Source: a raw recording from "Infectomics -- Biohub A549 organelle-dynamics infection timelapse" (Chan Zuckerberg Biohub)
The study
Live A549 human lung adenocarcinoma cells carrying a fluorescent organelle reporter are imaged in 3D over time on Mantis, a label-free and light-sheet fluorescence microscope, under three conditions: uninfected, Zika virus and dengue virus (both MOI 5).

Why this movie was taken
It is one of many fields collected to follow organelles and cell state over time in each condition; it was not chosen for what it shows. This well received Zika virus at MOI 5. Top: SEC61B (green, endoplasmic reticulum), a projection that may not span the full cell depth, shown at gamma 0.7; the brightest parts can saturate. Bottom: label-free phase of the same field, a single plane. The archive lists a viral sensor (magenta), but this well shows only background there, so no channel reports which cells are infected. 50 frames, 30 min apart, from 4 h to 28.5 h after infection (taking the archive's time as that of the first frame). 0.170 µm per pixel; no scale bar or clock is printed. Contrast is fixed; bleaching, drift and focus are uncorrected. Fields of one well may overlap.

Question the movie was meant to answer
Do ER distribution and brightness, cell shape, cell number and phase appearance change over this period after Zika virus is added, and if so how and when?

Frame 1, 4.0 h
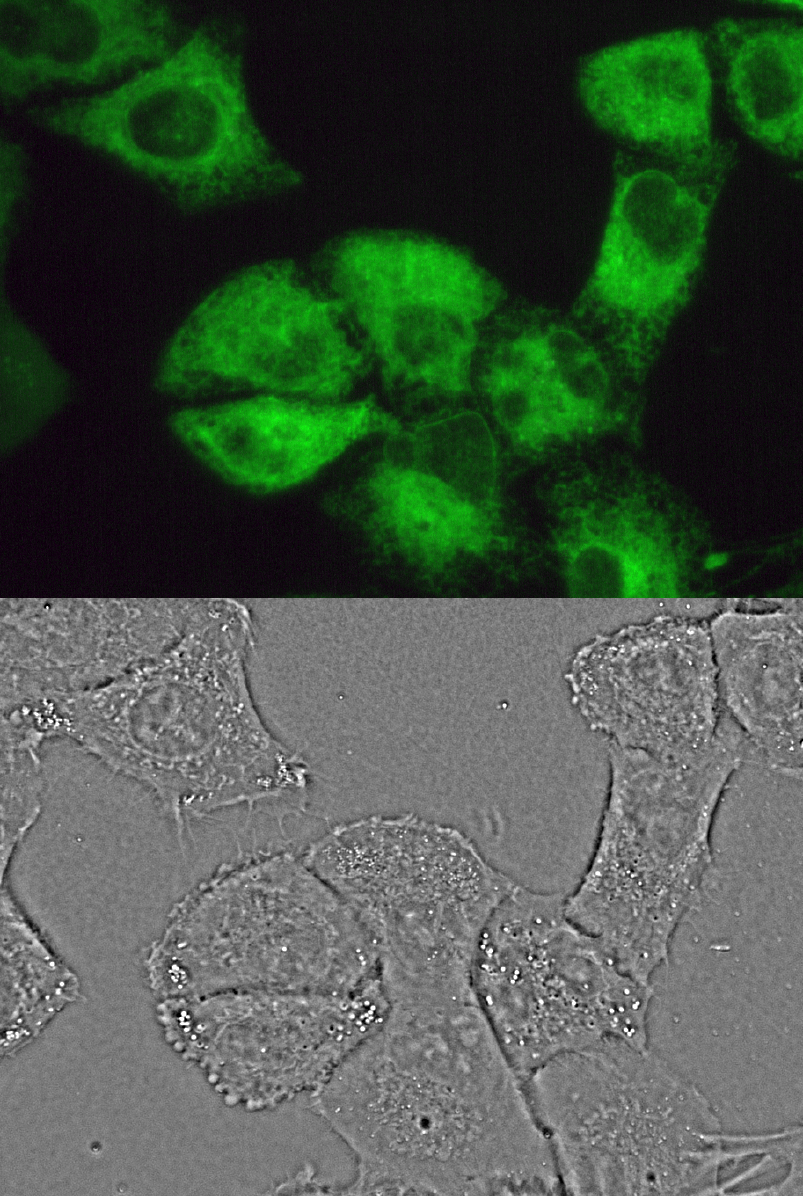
These A549 cells are lung epithelial cells whose ER carries tagged SEC61B, a subunit of the translocon that threads new secretory and membrane proteins into the ER. The ER is continuous with the nuclear envelope, so the reporter outlines nuclei, fills the perinuclear cytoplasm and thins into a peripheral network. Zika depends on this organelle: in other work, its polyprotein is made at ER translocons, and its RNA is copied in small pockets of remodelled ER membrane, individually too small to resolve here. The experiment asks whether that takeover, or the cell's stress response, reshapes the ER and eventually the cell.

At 4 h, the ER looks largely intact. Lacy reticulum reaches the edges of the flatter cells, and a fine nuclear rim surrounds the large, off-centre nucleus in the lower cluster, beside a dense ER mass. Reporter level and cell thickness vary between neighbours, so brightness alone cannot identify infection. One cell has several ER-free hollows, perhaps nuclear lobes or vacuoles. In phase, most cells are spread and attached, with refractile granules, probably lipid droplets or lysosomes; a tightly apposed pair has a knobbly, ruffled or blebbing margin. Without an infection readout, this is a varied baseline, probably early in any viral cycle.

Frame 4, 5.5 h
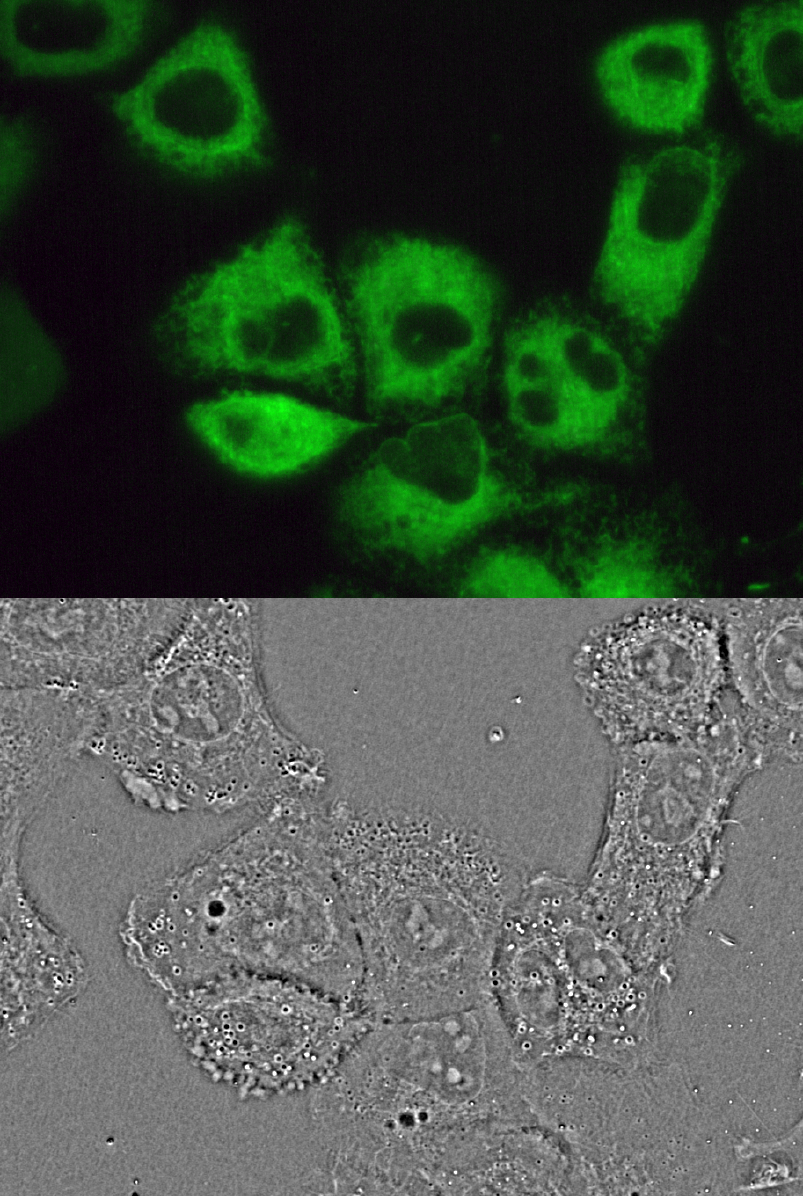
The cells are still remodelling their edges and migrating, with no clear ER collapse or death. The upper cell of the apposed pair changes most: it raises a narrow protrusion by 4.5 h, ruffles by 5 h, then spreads into a flatter, angular shape with lacy ER extending into it. Actin-driven protrusion probably powers this, with ER following along microtubules. Its lower neighbour stays compact and knobbly, so the behaviour is cell-specific.

Nuclei and nucleoli sharpen in nearly every cell together, while granules gain dark centres and peripheral ER fades; a focus shift explains this better than ER withdrawal. The sharper view resolves the earlier hollows: phase shows two nucleolus-bearing bodies matching them, so they are most likely lobed nuclei in a binucleate cell, not vacuoles. Fine ER-marked lines inside neighbouring nuclei are probably envelope folds. Similar nuclear shapes occur in uninfected cancer cells, so nothing here identifies Zika's effect.

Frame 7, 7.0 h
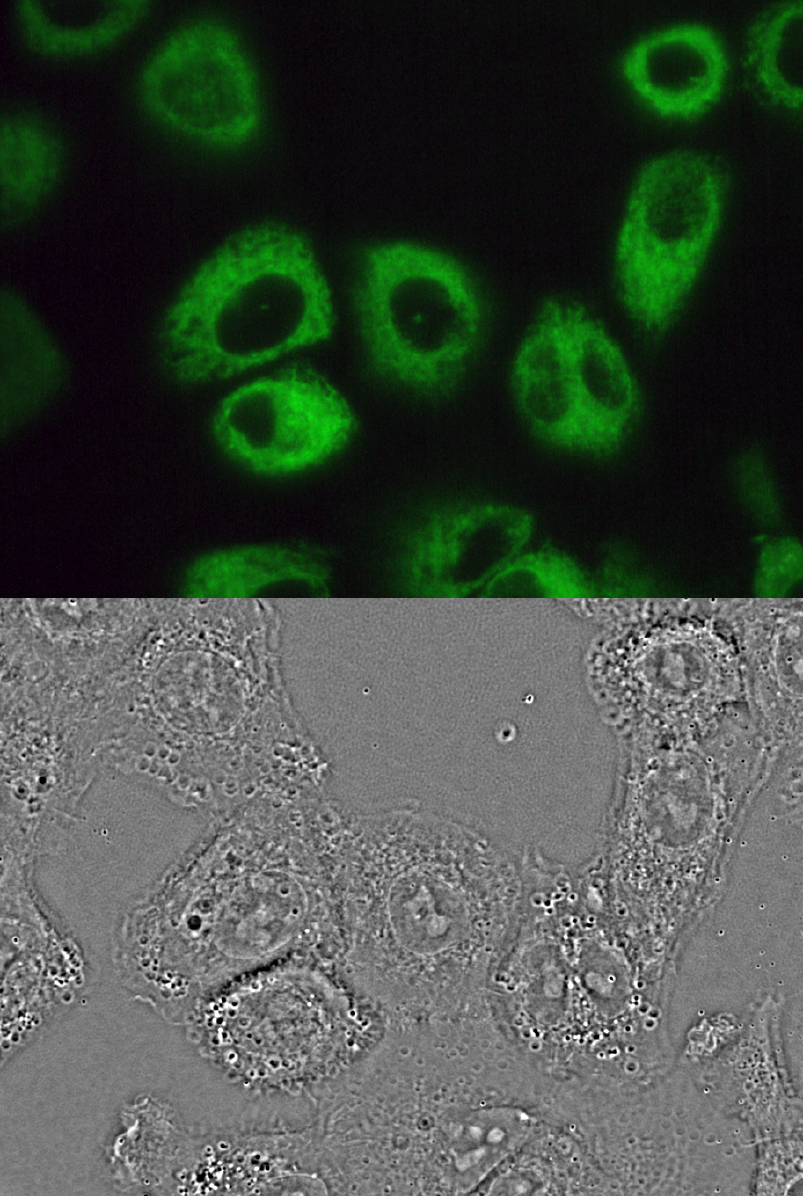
These A549 cells keep migrating and repositioning their nuclei, with no visible death or ER collapse. The clearest mover is the cell below the central one: its lobed nucleus travels roughly 13 µm away from the cluster, folding and then elongating, while phase shows a thin cytoplasmic sheet left behind. Actomyosin and microtubule motors probably drive this, and the dense ER travels with the nucleus. The compact cell keeps a pointed end until 6.5 h, then appears rounder. A ruffled neighbour enters from below.

By 7 h, lacy peripheral ER disappears across the field, but phase still shows the central cell broadly spread. Some nuclei gain an ER veil while the compact cell's nucleus becomes clear, so a higher optical section explains this better than Zika-driven ER withdrawal. The binucleate cell's paired hollows now appear as one, supporting nuclear lobes. Small ER-marked spots persisting inside two nuclei fit envelope invaginations.

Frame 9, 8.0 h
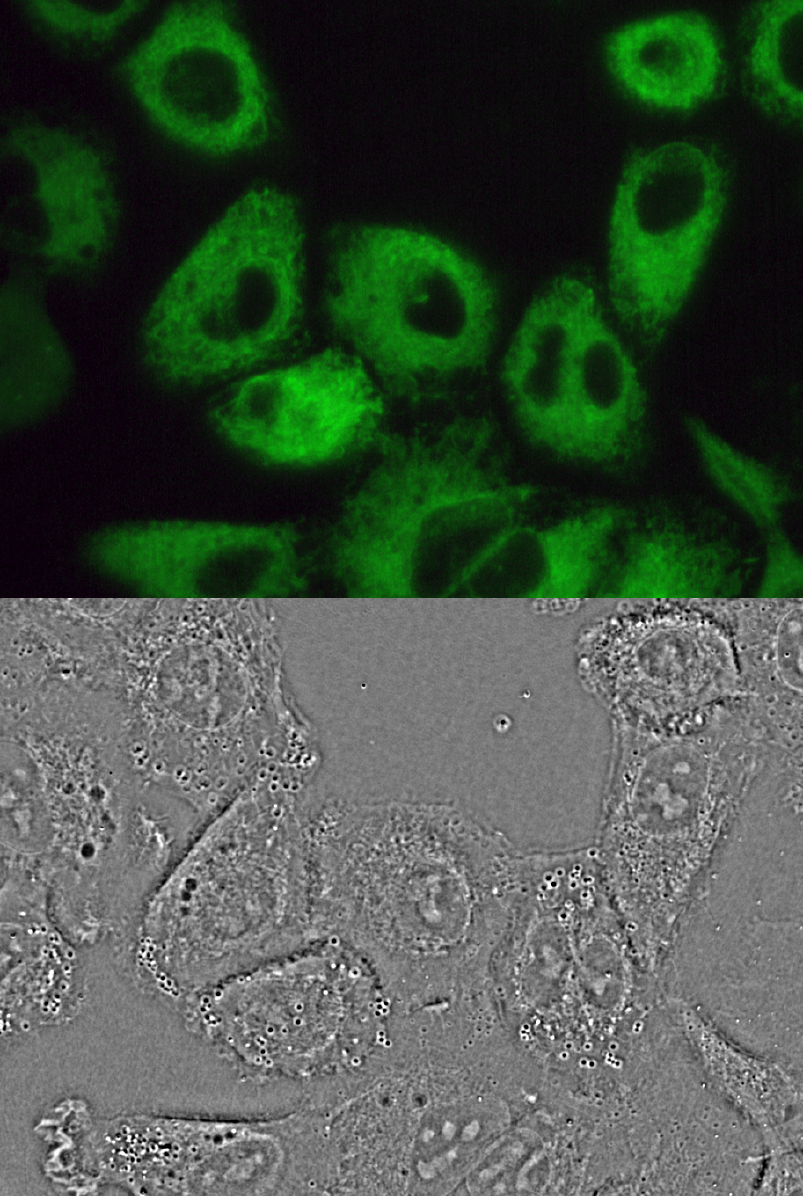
These A549 cells keep spreading and crawling, and their ER still forms a continuous reticulum with no visible collapse or death. The granule-rich cell at the lower left advances its ruffled front by roughly 10 µm, and its ER lengthens behind it. The small cell at the lower right changes from a ruffled end to a narrow, tapered protrusion by 7.5 h, with ER filling it by 8 h. The upper cell of the apposed pair becomes more wedge-shaped. Actin assembly probably drives these edges, with ER drawn along microtubules.

Lacy ER returns in many cells at once, including thin strands beneath the central cell, while some nuclear profiles shrink. A lower optical section fits this best, supporting the earlier view that peripheral ER had not withdrawn. The spot in the central nucleus now meets a notch in its rim, strengthening the case for an envelope invagination. None of this identifies a Zika effect.

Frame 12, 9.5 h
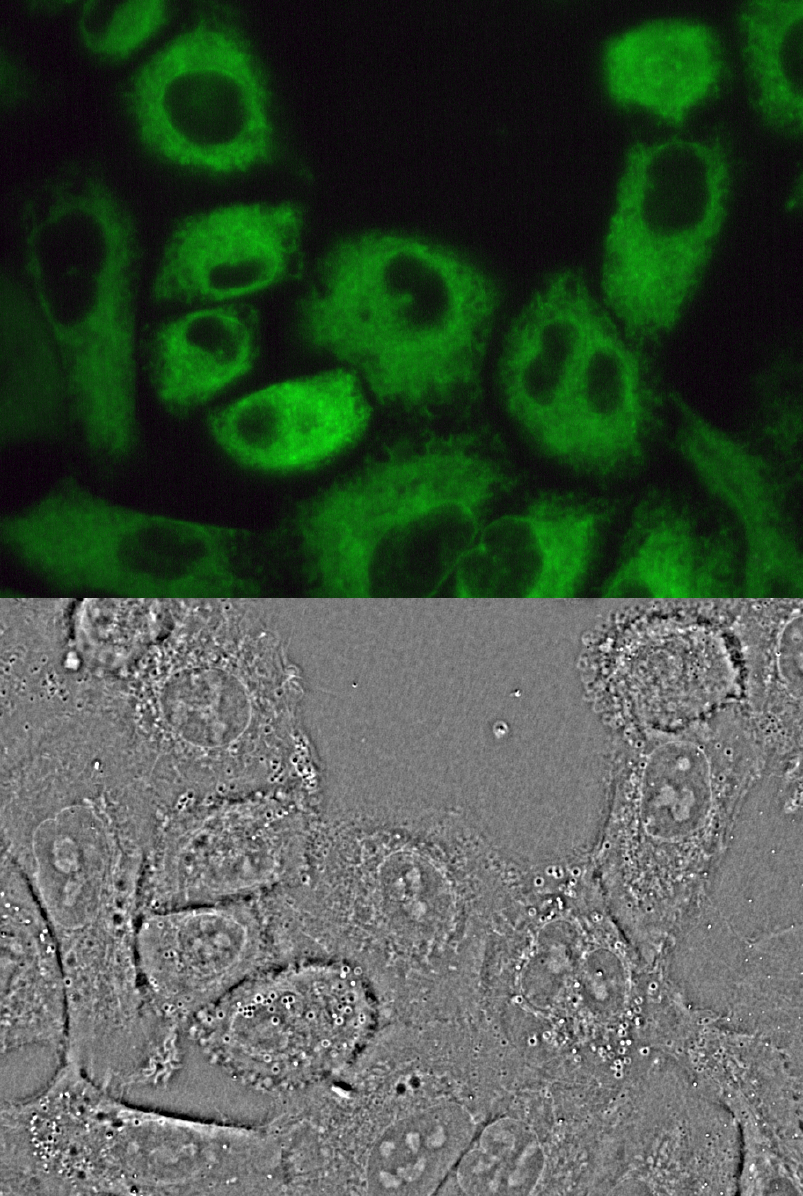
The upper cell of the apposed pair completes mitosis, so this cell can still cycle and partition its ER about 9 h after Zika was added; whether it is infected is unknown. At 8 h it is spread, with an intact nucleus. By 8.5 h it has rounded to roughly 19 µm, retraction fibres anchor it, and its nuclear outline is gone. Thick ER profiles surround a small ER-poor centre, probably holding the chromosomes and spindle; such clearance in other cells helps keep membrane off chromosomes.

By 9 h two daughters lie side by side, so chromosome separation and cleavage took under 30 min. By 9.5 h both have ER-bounded nuclei and are spreading, and nucleoli show in the lower one. This abrupt ER change is therefore mitotic and reversible, not viral collapse.

Elsewhere, the dim left-hand cell moves in and elongates, while the granule-rich cell spreads toward it. The central nucleus keeps its ER-filled inpocketing, further supporting an envelope invagination.

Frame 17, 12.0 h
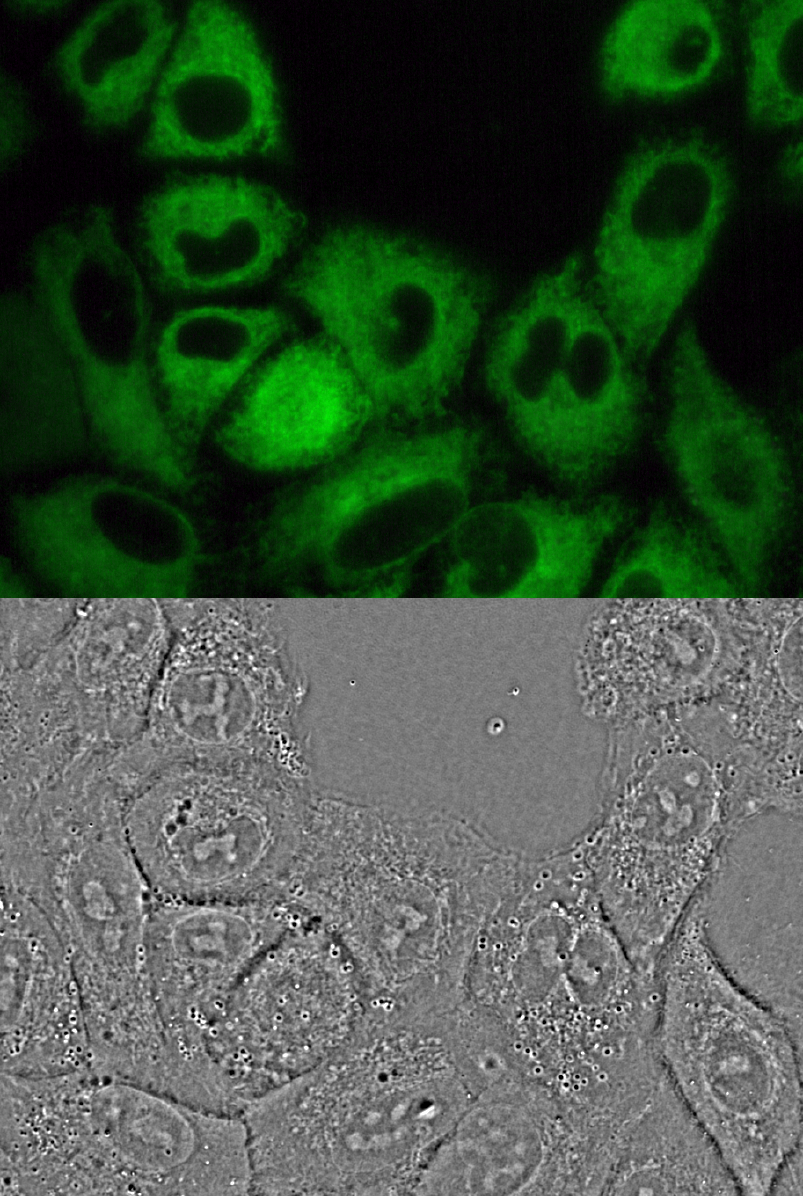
The two daughter cells are rebuilding their interphase architecture, so division has yielded two viable cells by 12 h. Both nuclei enlarge and their nucleoli become clear, while reticular ER fills the widening cytoplasm. The nuclei lie on the sides facing each other, with more ER beyond them; the upper nucleus becomes kidney-shaped, its hollow facing away from its sister, perhaps around the centrosome left at the old spindle pole. The lower daughter extends first a downward process, then an upper corner, and becomes triangular.

The compact neighbour blebs around 10.5 h, briefly rounds, then broadens against the central cell without dividing. ER covers its nuclear hollow, probably because the nucleus leaves the imaged section, although early mitosis is not excluded. The rounded cell at the upper right also flattens, revealing its nucleus, and neighbours spread across the gap at the lower left, joining a more continuous sheet. With ER still reticular and no visible death, cell-cycle and spreading changes dominate over any recognizable Zika effect.

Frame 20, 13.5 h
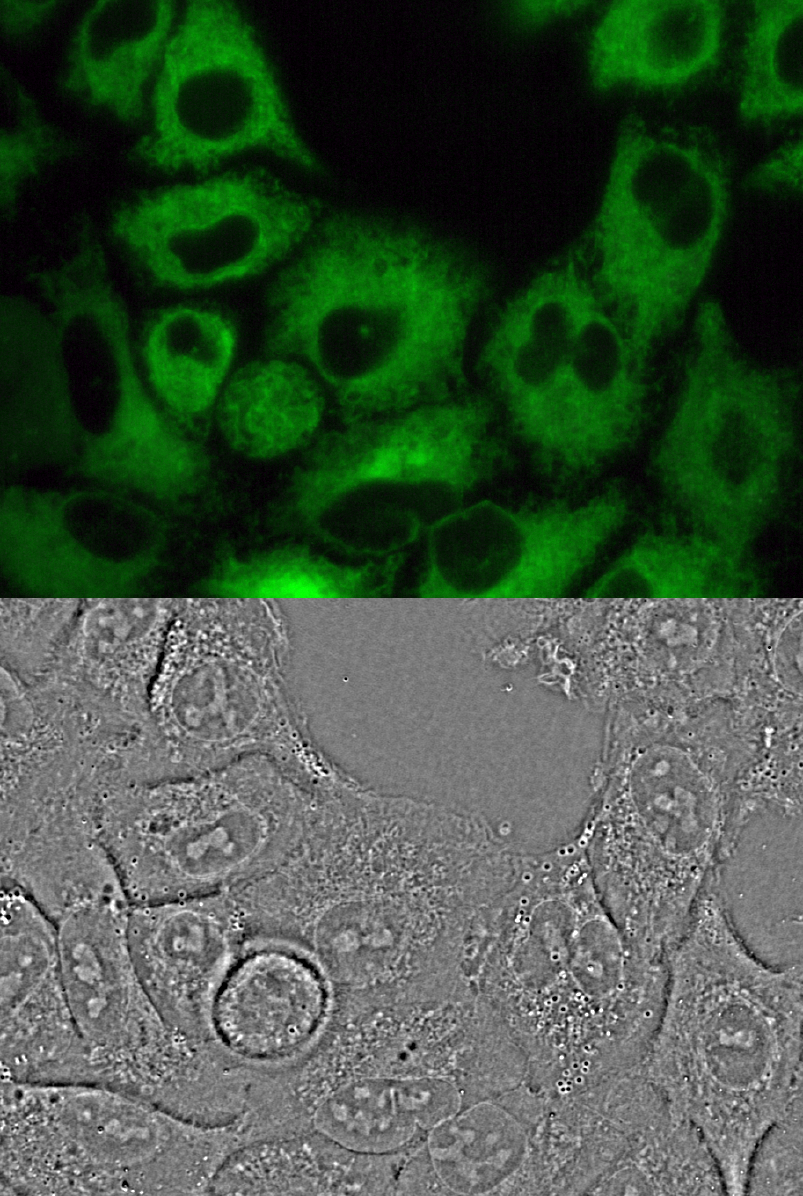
The compact cell rounds up, most likely entering mitosis. It keeps a pointed corner at 12.5 h, pulls in an angular, knobbly margin by 13 h, and becomes a smooth sphere about 16 µm across by 13.5 h, somewhat smaller than its neighbour when dividing. Cortical actomyosin tension and loosened adhesions probably drive this. Its ER changes from a dense mass to coarse, mottled profiles, and no nuclear outline or nucleolus is visible. This favours the early-mitosis alternative over the nucleus merely leaving the section at 12 h, but without a visible chromosome plate or spindle clearing, detachment or early death remains possible.

The flat, dim cell below reorganizes its ER without rounding: a bright patch gathers on one side of its intact nucleus by 13–13.5 h, beside a large dark granule, while lacy ER persists around it. ER clusters and perinuclear masses are where Zika concentrates replication in other cells, though mainly from about 16 h [PMC10754076]; a normal ER-rich area near the centrosome looks similar.

The lower daughter's ER gathers below its nucleus. The central nucleus shifts toward the rounding cell and keeps its ER-marked spot. No field-wide ER change is evident.

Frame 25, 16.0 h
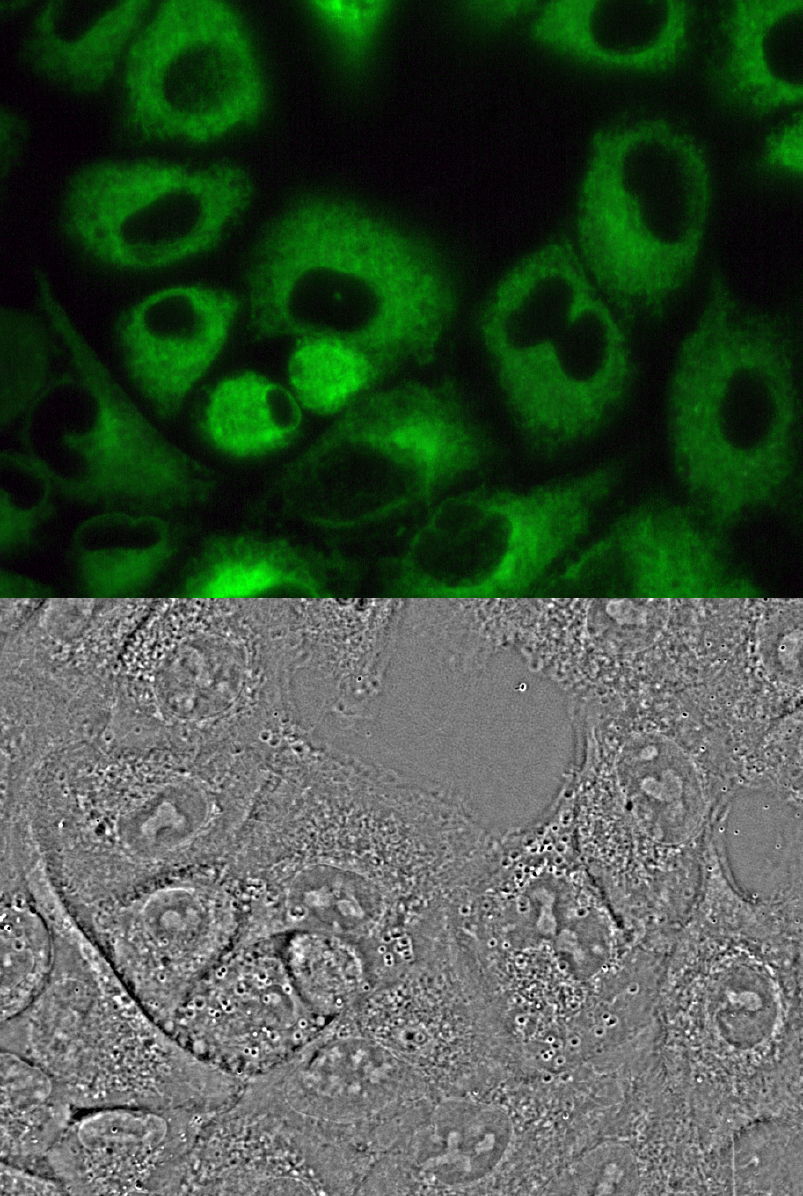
The compact cell divides, so its rounding at 13.5 h was mitotic, not detachment or death. By 14 h it has become two daughters, meaning anaphase and cleavage fit within 30 min, but recovery is slower. Dense ER fills both small bodies, probably because they remain thick and poorly spread. Only the left daughter shows a clear ER-bounded nucleus, as a small hollow at 15.5 h that enlarges by 16 h; the other's nucleus may lie outside the section.

The granule-rich lower-left cell also rounds by 15 h and forms a pair by 15.5 h. By 16 h both partners show ER-bounded nuclei and one has flattened, so this too is probably a completed division. Three cells have now divided since Zika was added, though their infection status is unknown.

The dim neighbour stretches a thin, ER-filled tail and its nucleus becomes deeply indented, probably as it migrates and is squeezed. A cell spreads into the upper gap. No ER collapse is evident.

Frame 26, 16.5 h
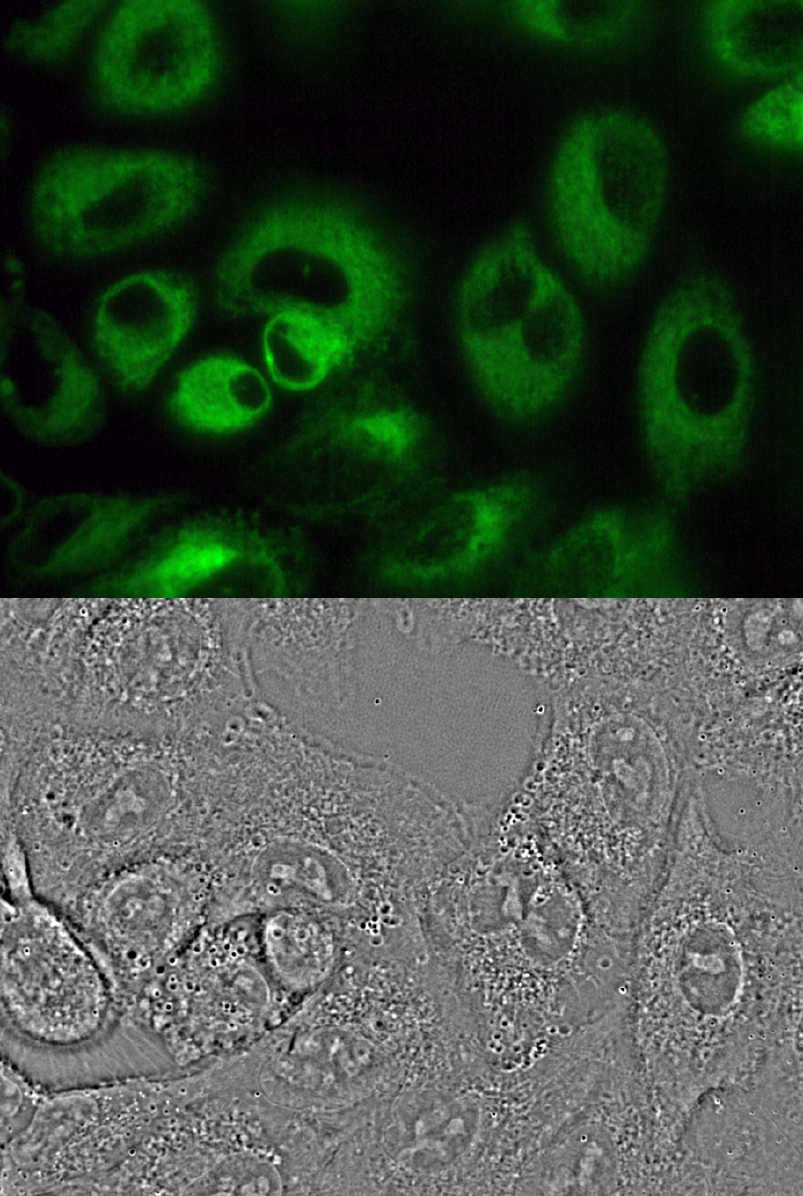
The dim, stretched cell at the left contracts abruptly, most likely entering mitosis: within 30 min it gives up the long edge that wrapped its neighbours and becomes a thick oval roughly 18 by 22 µm, partly cut by the field edge. Phase shows a bright, sharp margin, a narrow stalk still attached above and a striated sheet or retraction fibres below, where its cytoplasm had been. The smooth nuclear rim and nucleoli of 16 h are no longer clear; ER instead forms a thick crescent around a ragged ER-poor space. Actomyosin contraction and adhesion release probably drive this. A tail retraction around an intact nucleus remains possible, and nothing shows death.

The right-hand daughter now displays a complete ER-bounded nucleus with a membrane line across it, probably a fold. Phase already showed this nucleus at 16 h, so it had been outside the ER section rather than late to reform. Both sisters' nuclei sit on their facing sides, as in the first division. The central nucleus becomes concave toward this daughter, probably through crowding, and keeps its ER spot.

Elsewhere ER veils several nuclei, fitting a section change, not Zika-driven remodelling.

